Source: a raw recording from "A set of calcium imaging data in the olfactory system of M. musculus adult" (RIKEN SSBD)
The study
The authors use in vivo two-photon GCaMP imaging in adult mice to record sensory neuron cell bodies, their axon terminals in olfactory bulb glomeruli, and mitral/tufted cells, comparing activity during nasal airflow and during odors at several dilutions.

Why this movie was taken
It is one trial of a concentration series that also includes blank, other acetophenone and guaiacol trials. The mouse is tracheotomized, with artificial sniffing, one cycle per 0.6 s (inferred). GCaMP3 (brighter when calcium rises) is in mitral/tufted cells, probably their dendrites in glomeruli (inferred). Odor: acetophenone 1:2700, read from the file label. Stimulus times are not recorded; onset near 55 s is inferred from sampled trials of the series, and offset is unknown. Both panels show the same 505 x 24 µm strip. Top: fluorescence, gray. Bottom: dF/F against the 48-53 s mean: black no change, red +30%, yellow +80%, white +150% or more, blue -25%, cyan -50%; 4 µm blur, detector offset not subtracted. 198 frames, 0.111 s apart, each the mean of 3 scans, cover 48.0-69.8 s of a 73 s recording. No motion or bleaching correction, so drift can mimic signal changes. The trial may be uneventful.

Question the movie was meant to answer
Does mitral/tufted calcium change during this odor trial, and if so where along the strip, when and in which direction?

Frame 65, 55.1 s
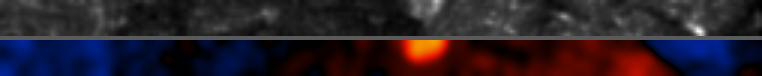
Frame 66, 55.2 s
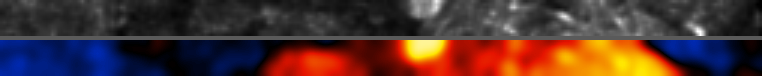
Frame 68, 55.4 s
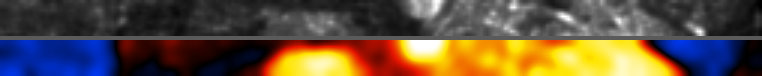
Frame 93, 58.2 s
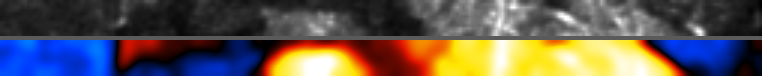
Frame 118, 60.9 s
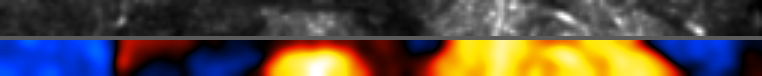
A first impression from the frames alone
A first-responding cell or tuft shuts down and falls below its pre-odor level while its neighbours stay driven. Frames: it rose one frame before the large and dim-middle patches (55.1 s), reached about +150% by 55.3-55.4 s, and fell from 56.3 s with shrinking sniff rebounds. It crossed baseline near 60 s, reached about -12 to -15% while both neighbours were still strongly raised, and never fully recovered. The notes report the same sequence at 1:100. Inference: a shared fall in sensory input cannot explain it, and plain adaptation should not go below baseline unless airflow-driven activity is lost too. Depolarization block fits poorly, since it would tend to keep calcium high. Candidates are a juxtaglomerular (external) tufted cell cut off by periglomerular feedback, a long afterhyperpolarization, or the edge of another glomerulus whose sensory axons adapt strongly. If it is one cell, the same odor is signalled by an early transient channel beside a sustained one.

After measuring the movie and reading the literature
Earliest smell response fades while neighbours keep firing
In two of two trials with one odor in a single mouse, a small patch of the brain's smell centre lit up first and faded within about five seconds while neighbouring patches stayed bright, but its dip below resting level during the odor was no bigger than in three trials where it did not respond, so ordinary strong adaptation is the likeliest explanation.

The cause could not be tested: these movies contain no sensory-axon imaging, z-stack or drug trial. What is seen comes from one patch in one mouse, in two acetophenone trials and three controls.

The core event is real. In 2 of 2 acetophenone trials the patch starts one 0.11 s frame before all five other fast-responding regions measured, and fades to rest in about five seconds (four at 1:100). The lead is not exclusive, since 9 of 280 and 10 of 299 other blocks rise comparably in that first frame, some at the patch's border. There is no response in the blank or either guaiacol trial (0 of 3).

Two parts fail. The dip below rest while neighbours are driven is -0.14 and -0.15 near 60.9 s, but -0.18 in the blank and -0.15 in both guaiacol trials. A deeper dip, about -0.3 and larger than in controls, follows the common end of the response, when three of five neighbours at 1:2700 and two of five at 1:100 are also at -0.17 to -0.33. So undershoot gives no evidence of a private shutdown. Nor does shape argue for one cell: the patch widens toward the cut edge to 27-29 µm and rests at neuropil brightness.

Averaging three scans and display scaling cannot create a five-second decay; clipping is at most 0.1% in the patch. Averaging does limit the lead to one frame, the strip's crop hides the structure's identity, and uncorrected drift can explain the in-odor dip. Registration during the odor was unreliable.

I infer strong adaptation of a sensitive glomerulus (about 65%). Four of five neighbours hold 0.91-1.13 of their early response at 1:2700 and only 0.34-0.59 at 1:100. A separate left patch fades strongly to guaiacol 1:100 (0.99 to 0.15) and little to 1:300 (0.96 to 0.75 at 60 s). Against this, dim-middle hardly adapts at either dilution (0.95, 0.93), the onset-decay correlation is moderate (rho 0.37-0.48), and uniform decay would also suit one cell. Airflow modulation is no help: kept at 1:2700, reduced at 1:100, but reduced in guaiacol trials too.

This kind of behaviour is known: glutamate imaging found highly adapting glomeruli at higher concentration beside little-adapting ones, and circuit feedback contributes to adaptation. The record has no paper text; the likely source, Iwata et al. 2017, could not be opened. Left over is the pairing of earliest onset with complete fading, in two trials.

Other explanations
1. Active postsynaptic shutdown of one tufted cell or tuft by local feedback (about 15%). For: uniform decay; output can adapt more than input over repeated pulses; postsynaptic block reduces adaptation of glutamate input. Against: odor-period undershoot exceeds the controls in 0 of 2 trials; wider than a typical juxtaglomerular soma; other patches show graded versions.
2. Lateral inhibition by other glomeruli (about 8%). For: reported for late-activated glomeruli. Against: this patch is the first activated, opposite to that rule.
3. Depolarization block of sensory axons or terminals: not separable here from adaptation, included in the main explanation. The first reader's objection applies to block in the imaged cell, not to lost input (inference).
4. Long afterhyperpolarization of one cell (about 4%). For: post-odor dip deeper than in controls. Against: other patches share it.
5. Movement, focus, vessel or bleaching (about 4% for the transient). Against: repeats in place in 2 of 2 acetophenone trials, 0 of 3 controls. For: in-odor registration was unreliable. Drift does account for the small in-odor dip.
6. Indicator saturation or depletion (about 4%). Against: at 1:2700 dim-middle reaches larger dF/F and stays high.

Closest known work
Nearest, PMC8059884 (opened, passages): glutamate imaging on mitral/tufted dendrites in single glomeruli. Sniff-by-sniff responses change to highly adapting ones at higher concentration, other glomeruli show little adaptation even to the same odorants, and calcium and glutamate match closely. Same: an adapting unit beside sustained ones, with a concentration effect. Differs: other odorants; the passages read do not pair earliest onset with complete decay. Only that pairing, in one patch and two trials, is left as possibly new.
PMC8578712 (opened): postsynaptic block reduces adaptation of glutamate across inhalations, so circuit feedback has a part.
PMC8474650 (opened): output declines more than input over repeated pulses; different time scale.
PMC12236928 (opened): earliest-activated glomeruli and cells are stable across concentration, late ones suppressed; no fading of the earliest in the passages read.
PMC6397951 (opened): onset latencies are glomerulus-specific.
PMC3578271 (opened): juxtaglomerular onset responses.
PMC11908152 (opened): non-monotonic glomeruli, stated not to be rapid adaptation.
Lecoq 2009, PMC6666444: title only, from citing papers; not open.

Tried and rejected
Undershoot as a sign of shutdown: rejected for the odor period (0 of 2 trials exceed 3 controls). Loss of airflow-locked modulation as proof of shutdown: mixed. At 1:2700 sniff amplitude at 58-61 s is 3.2 against 2.3-2.5 before the odor, so kept; at 1:100 it falls from 1.4-1.8 to 1.0, then 0.1-0.3, but the right neighbour also falls to 0.1-0.2 after the odor; in guaiacol trials the spot's modulation also drops to 0.2-0.3 at 58-61 s without any response. Sniff phase: spot about 90 degrees (0.15 s) ahead of the right neighbour at 1:2700, weak because the spot is decaying steeply and frames are 0.11 s apart. My first draft said display clipping lowers the peak; the count shows it is negligible. The block correlation p values are not used. Raw 28 Hz scans are not available.

